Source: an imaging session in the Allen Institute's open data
# Somatostatin cells in visual cortex: gaze rearranges their preferences, drowsiness mutes their answers

Somatostatin (Sst) interneurons are often described as cells that pool the activity of a wide patch of cortex and return it as inhibition. Such cells might be expected to care little about a small shift of the eye. Most of the seven Sst cells recorded here, in the primary visual cortex of one mouse, cared a great deal. A shift of several degrees could cut a cell's response to one photograph sixfold while more than doubling its response to another.

Arousal mainly changed the size of the responses, about fivefold between its extremes. Preferences survived moderate swings of arousal, but shifted when the mouse was at its drowsiest. The session shows this well because the mouse abandoned its task partway through, grew drowsy, and then roused itself without going back to work. The cells followed its wakefulness much more closely than its effort.

## The circuit and the experiment

Other work has established the outline of the circuit. Sst cells in the upper layers are excited by surrounding pyramidal neurons and inhibit those neurons' dendrites. They help produce surround suppression, the weakening of a response when a stimulus grows large (reviewed in Frontiers in Neural Circuits, 2013, PMC3650670). Their excitatory synapses facilitate, growing stronger during repeated firing, so their inhibition arrives with a delay (studied in whisker cortex; Journal of Neuroscience, 2023, PMC10601374). They inhibit, and are inhibited by, a second class of interneuron, the VIP cells (eLife, 2020, PMC7591255).

The seven cells lay 275 micrometres deep, probably in lower layer 2/3, in a four-month-old male mouse. They carried the calcium indicator GCaMP6f and were imaged 31 times a second for 75 minutes. A response here means the rise in fluorescence after a picture appears, allowing for the fading signal from the previous one. Ratios of responses are not ratios of firing rates, and the indicator probably exaggerates them.

The head-fixed mouse stood on a running disc. For an hour, one of eight photographs flashed for a quarter of a second every three quarters of a second. The picture repeated and then changed, and a lick after a change earned water. About one flash in 27 was omitted. The mouse knew the pictures from 13 earlier sessions. Five minutes of grey screen came before and after the task, and ten showings of a 30-second film ended the session.

The mouse worked for 24 minutes, and not very well. It caught 32 of 78 changes (41%), while licking to 17% of comparable unchanged flashes. It then never licked again, and let 214 changes pass.

## The cells are nearly silent until there is something to see

All seven cells responded to the flashes. Their signals began to rise 55 to 95 milliseconds after picture onset and reached half height at 120 to 155 milliseconds. The cell bodies responded 3 to 11 times more than the surrounding tissue, whose signal, including some stray screen light, is excluded from the response sizes given here. Each cell answered two to five of the eight pictures with at least half its best response. The most effective picture drove the group about nine times more than the least effective.

No cell was reliably suppressed by any picture, but there was little visible background activity to suppress. In nine and a half minutes of grey screen the seven cells together produced 11 detectable calcium transients, 3% of their rate during the task. Running raised their fluorescence by 6.2% among the pictures but only 0.6% on grey, where the mouse ran for about 45 seconds.

Movement therefore amplified these cells while hardly driving them. That agrees with the finding that running activates Sst cells during visual stimulation but hardly at all in darkness (eLife, 2016, PMC5030095). The likely reason is that they need vigorous firing from nearby pyramidal cells to cross threshold. Only large responses count as transients, so sparse or steady spiking could have gone unseen, as could cells too quiet to be found at all.

## A small eye movement rearranges picture preferences

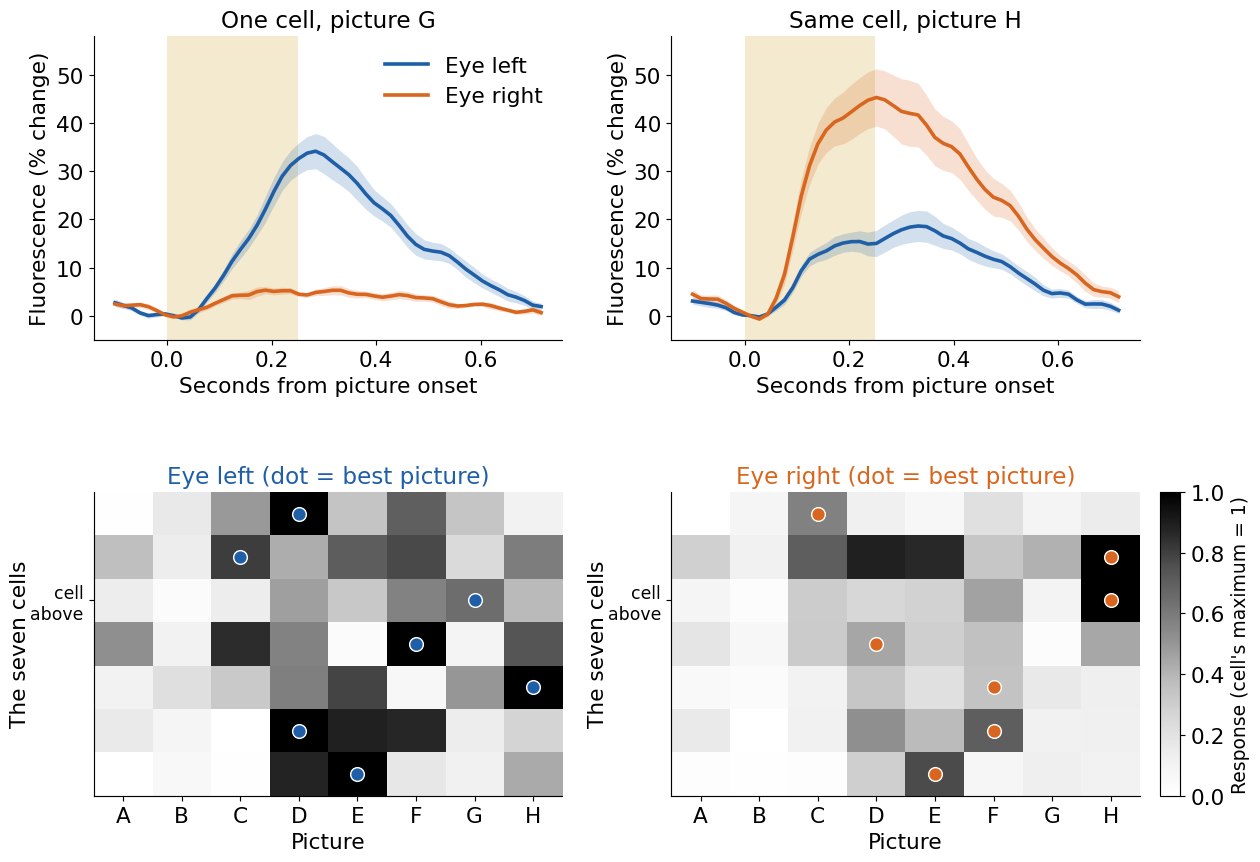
*Top: one cell's responses to two pictures at two eye positions. The beige band marks the flash. Bottom: all seven cells and all eight pictures. Left and right are as seen by the eye camera.*

The mouse made about five quick gaze shifts a minute during the task. Leaving aside periods of narrow pupil, the quarter of flashes with the eye furthest left and the quarter with it furthest right numbered about 800 each. The two positions differed by 4% of the width of the eye opening, which is roughly 5 to 8 degrees by an uncalibrated estimate. Pupil size and running speed were similar in the two sets.

The cell in the figure responded about six times more to picture G with the eye left. It responded 2.6 times more to picture H with the eye right. This reversal held in both the early and late parts of the session, and when the mouse stood still. Cells could also move in opposite directions for the same picture. From left to right, one cell's response to picture D fell eightfold while another's doubled.

Across the group, a cell's profile over the eight pictures correlated at 0.85 between separate trials at the same eye position, but at only 0.48 between positions. Five cells changed their profile substantially and two kept it.

The effect appeared from one flash to the next. On 228 occasions the eye moved between two flashes of the same picture. The resulting jump or drop in each cell was predictable from how that cell treated that picture at those eye positions on other trials (correlation 0.47). Its behaviour with other pictures predicted little (0.00 to 0.18). A general burst of arousal, or movement of the brain under the microscope, should not depend on the picture in this way.

Eye position also had a general effect: responses averaged about 1.5 times larger with the eye left, although two cells showed no such bias. Picture, behavioural state, recent history and slow drift together predicted 39% of a cell's flash-to-flash variance on held-out trials. Eye position raised this to 47%, and a little over half of that improvement came from the general effect.

The probable mechanism is ordinary geometry. When the eye moves, a different part of the photograph falls on the retinal region that feeds this piece of cortex. Because that mattered differently for different cells, they cannot all be reporting one common average of local activity. Each may weight its inputs unevenly across space or features, or may simply pool a different patch of cortex, since the cells lay well apart. Their receptive fields were not mapped, so this remains an inference, and a direct signal about eye position could contribute to the general effect.

## Responses grow fivefold from drowsy to alert

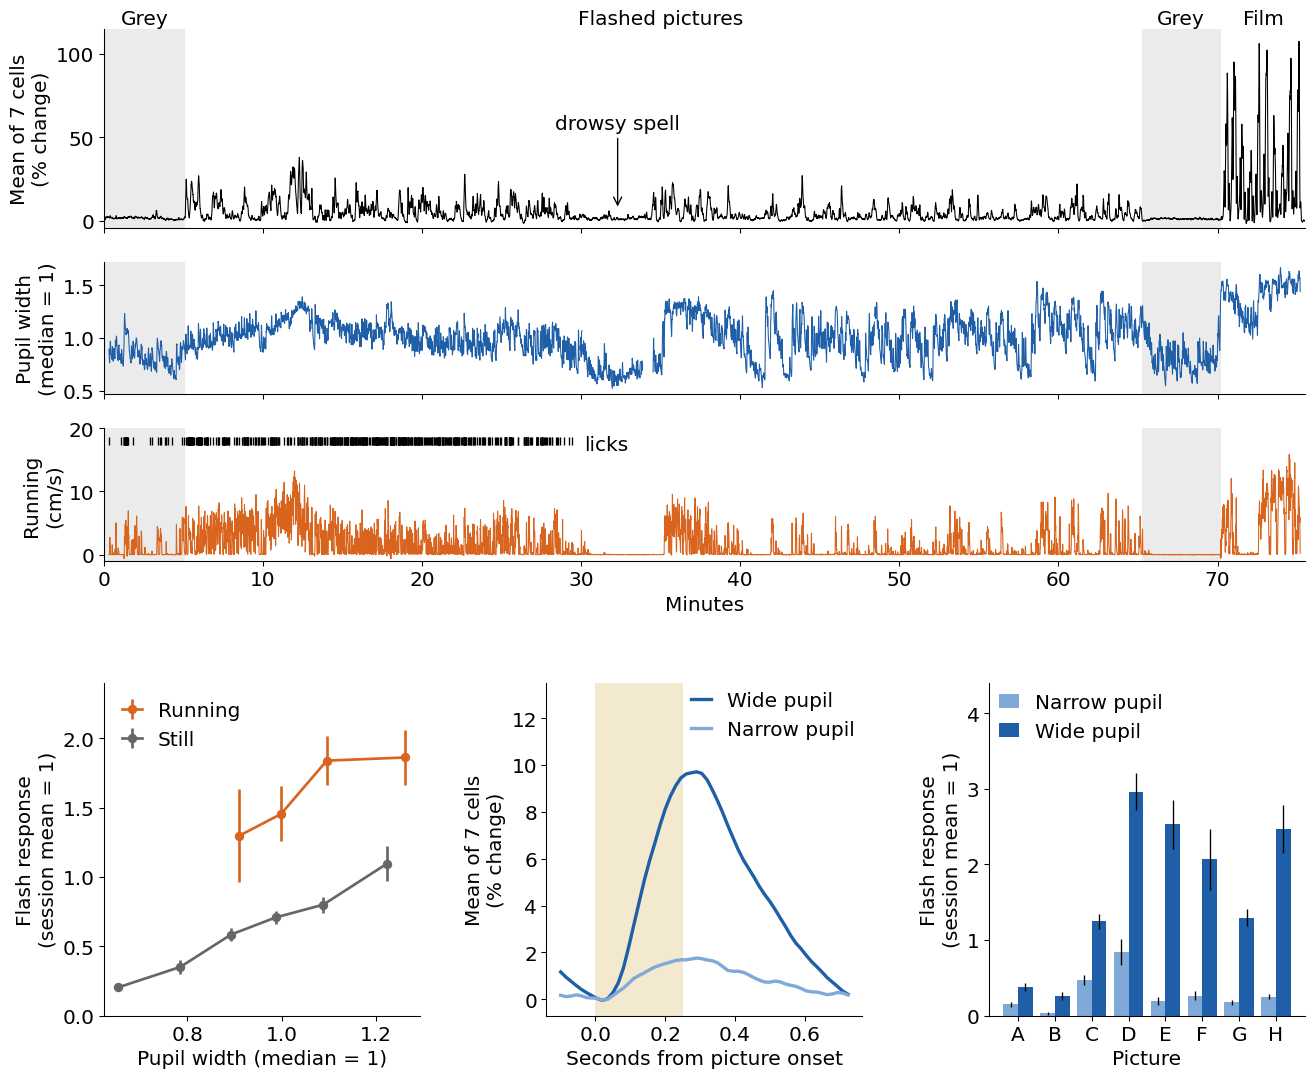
*Top: the whole session. Bottom left: responses grow with pupil width, and running adds to this. Bottom middle: the mean response in the widest and narrowest fifths of pupil size. Bottom right: the same two states, picture by picture. Error bars are standard errors.*

In the fifth of flashes with the widest pupil, responses were 5.2 times those in the fifth with the narrowest. Every cell showed this, with ratios from 3.2 to 9.6. Chance pairings of the pupil record with the responses never gave more than 2.3. Running was not required, since the ratio was 4.2 with the mouse standing still. At equal pupil size, running doubled the response (95% interval 1.7 to 2.2), although one cell gained nothing from it. The boost from running was 2.1-fold while the mouse worked and 1.4-fold after it gave up.

The larger responses made the pictures easier to tell apart. A single flash could be identified from the seven cells 70% of the time with a wide pupil and 32% with a narrow one, where chance is 12.5%.

Over most of its range, arousal roughly preserved what each cell preferred. Picture profiles correlated at 0.80 between the narrower and wider halves of pupil size, against 0.85 within a state. Between the extreme fifths, however, the correlation fell to 0.59, not far above that between eye positions. With the narrowest pupil, pictures A, C and D kept 28 to 39% of their wide-pupil response and the other five only 8 to 14%, so that every cell now preferred C or D. The drowsy eye also drifted vertically and its lids narrowed, so some of this change may begin in the eye.

About a minute after its last lick, the mouse entered a four-minute spell with a motionless disc, a tiny pupil and, toward the end, a drooping eyelid. Responses fell to 26% of their session average. The mouse then began to run, its pupil widened, and over the next four minutes responses averaged 127%. It did not lick once. The recovery rules out fading of the indicator as the cause of the collapse.

A wide pupil also lets in more light, and this session cannot fully separate that from arousal. The effect of running at equal pupil size shows that light is not the whole explanation.

In the simplest account of arousal, VIP cells switch on and silence Sst cells, which releases pyramidal neurons. These Sst cells did the opposite, as in the 2016 study above. Probably an aroused cortex sends them enough extra excitation to outweigh any added VIP inhibition. Acetylcholine or noradrenaline may also act on them directly; neither was measured.

The cells also fluctuated together for reasons that remain unexplained. With picture identity accounted for, their flash-to-flash variations correlated at 0.38. Allowing for pupil, running, history and drift lowered this only to 0.28, and eye position lowered it no further.

## Doing the task adds little beyond being awake

Responses were 1.8 times larger while the mouse was working than after it gave up. Most of that difference went with its running and pupil size. For the same picture, pupil and speed, the ratio was 1.3 (interval 1.1 to 1.5), and within ten minutes either side of the last lick it was 1.2. Single cells ranged from 0.7 to 2.1. Work came first and idleness second, and some cells dimmed over the hour while others brightened, so slow drift could account for the remainder.

The cells responded 1.4 times more to changes the mouse caught than to those it missed while working, a difference within the reach of chance (p = 0.1). The mouse more often caught changes to pictures that drove these cells well, and picture for picture there was no difference (p = 0.8). A plausible guess is that some photographs are simply stronger stimuli, both for this patch of cortex and for the animal. Nothing here points to a decision signal, though 78 trials could hide a small one.

## The second flash is stronger than the first

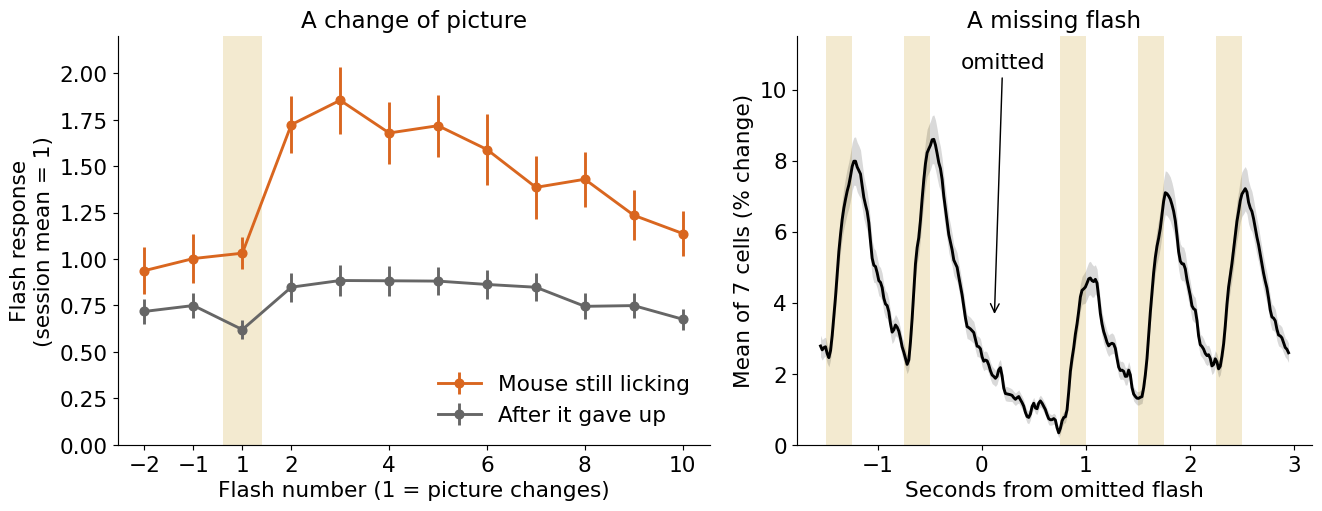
*Left: responses around a change of picture, with standard errors. Right: the mean signal around an omitted flash. Beige bands mark the change on the left and each flash on the right.*

Many visual cortical neurons respond most to a new picture and then adapt. As a group, these cells did not mark the change, the one event that could earn water. Across nearly 300 changes, their response to the new picture was 91% of their response to the last flash of the old one (interval 78 to 106%). Only one cell clearly responded more.

The rise came one flash later. The first flash evoked only 65% of the response to flashes two to four (interval 59 to 71%), and all seven cells leaned this way. The rise was largest after a caught change: as the mouse drank and became aroused, responses reached about 2.4 times the session average. But reward was not needed. The first-flash figure was 69% after the mouse gave up, and 73% when it was also standing still. By the ninth and tenth flashes, responses had sagged to 75% of their early level. That slow decline was not reliable in the still, idle mouse, so it may partly reflect ebbing arousal.

A gap also weakened the cells. They gave no detectable transient during any of the 180 omissions. When the same picture returned, after 1.25 seconds of grey instead of 0.5, the response was 63% of that before the gap (interval 56 to 71%). The figure was between 58 and 67% in every cell, and similar whether or not the mouse was working. One flash later the response had largely recovered. Cells that were merely tired by repetition should have responded more after a rest.

Facilitating synapses could explain both results. One flash would prime the inputs that it uses, a different picture would recruit unprimed inputs, and a pause would let the priming fade. In keeping with this, a cell's first response to an effective picture reached 74% of its later level if the previous picture had also driven it well, but only 50% if it had not.

There are two rivals. In this task VIP cells ramp up during omissions of familiar pictures (eLife, 2020, PMC7043888), so they could be inhibiting Sst cells just as the picture returns. The indicator also brightens more per spike when calcium is already raised, which could mimic priming, including the dependence on the previous picture. The size of the effect is accordingly uncertain: without allowance for the fading signal, the response after a gap was 76% rather than 63%. In the surrounding mesh of Sst fibres it was 87%, and the first flash reached 91% of the next three. If the effect is in the spikes, it would be a fast counterpart of the way Sst cells come to favour familiar stimuli over days (Journal of Neuroscience, 2021, PMC8287992).

## A film drives the cells far harder than the learned pictures

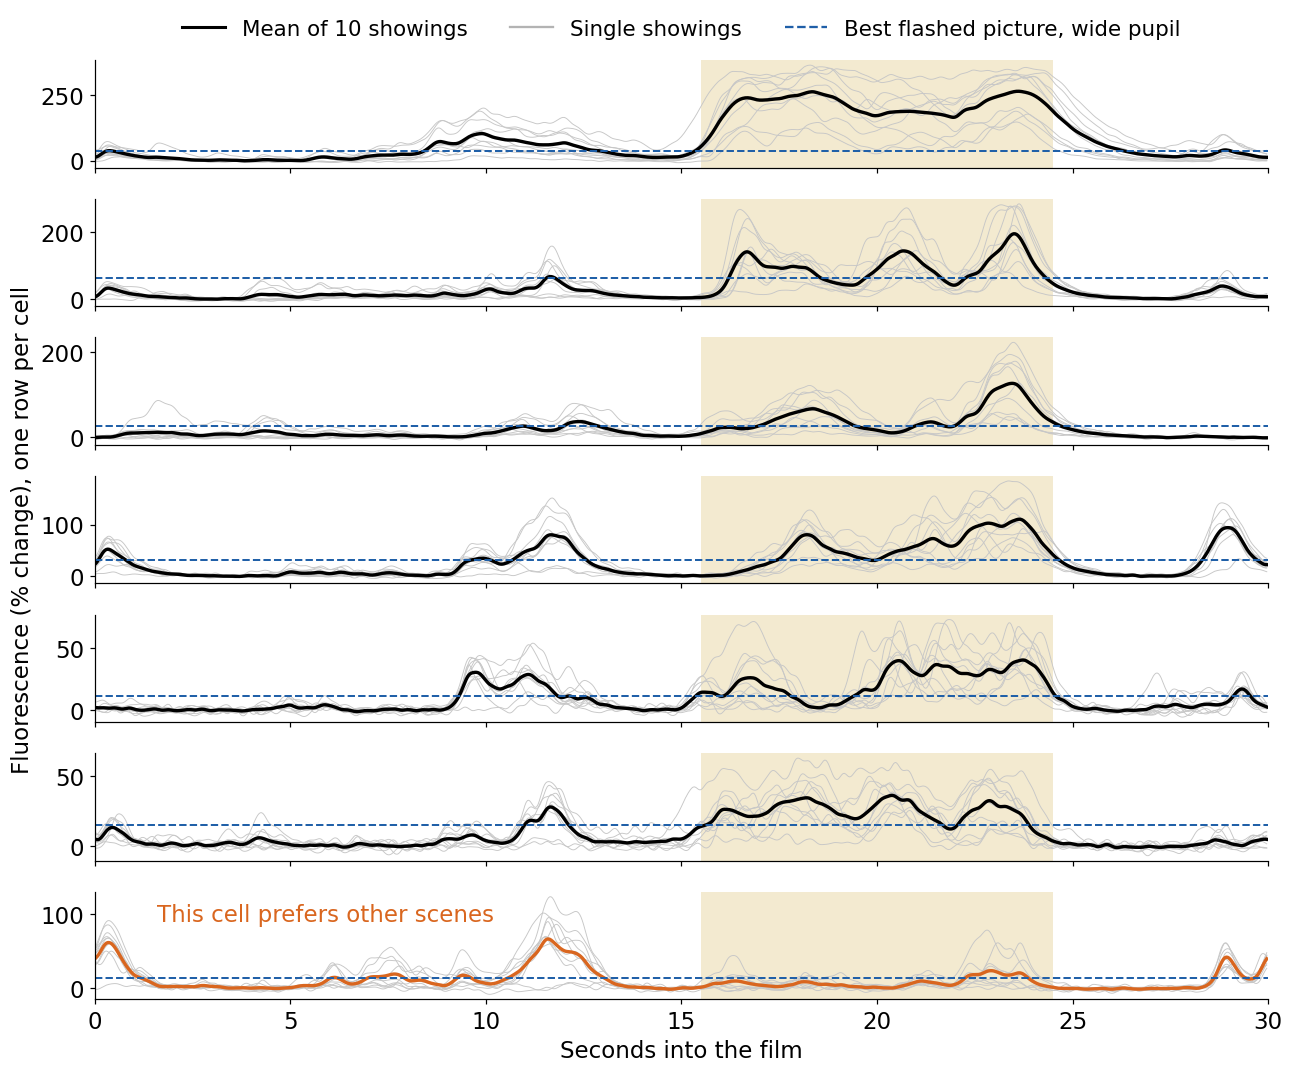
*Each row is one cell. The dashed line is its peak response to its best flashed picture with a wide pupil. The beige band marks the nine seconds that dominate six of the cells.*

A typical flash used only a small part of these cells' range. During the film, each cell's average response peaked at 2.4 to 7.2 times its peak for its best picture in the aroused mouse. The animal was unusually alert, its pupil having widened in the seconds before the film began. At comparable pupil sizes, though, mean activity was still 1.5 to 5.4 times that in the task. The time course repeated closely, with correlations of 0.64 to 0.92 between single showings.

Six cells concentrated 57 to 74% of their activity in the same nine seconds, and five of them peaked within 0.3 seconds of one another. The seventh gave that passage only 21% of its activity and peaked 12 seconds earlier. Its different taste did not stand out during the flashes, when it fluctuated with the others.

The strength of the main passage varied 2.6-fold between showings. Two of the four weakest came when the mouse was motionless with a smaller pupil. The other two came while it ran with its eye far to the right, although a third such showing was strong. This fits the effects of arousal and gaze, but ten showings cannot establish it.

Continuous, moving scenes probably keep pyramidal cells firing long enough for facilitating synapses to reach full strength, which a quarter-second flash may not. Calcium also accumulates during long responses. Allowing for that, the strongest quarter second of film added about two to four times as much signal as the best flash, and the difference in firing may be smaller still.

## What this suggests about Sst inhibition

In this one mouse, Sst activity was greatest when three things coincided: a suitable pattern on the right part of the retina, an alert animal, and stimulation that had already been going on for a moment. The cells gave little sign of signalling surprise or choice. If their output follows the calcium in their cell bodies, pyramidal dendrites here receive the most Sst inhibition during sustained, alert viewing, and somewhat less at the first sight of a new picture than on its next few repeats. A gaze shift would also change which Sst cells supply that inhibition. Whether this helps new input get through is a guess that would need pyramidal and VIP cells recorded alongside them.

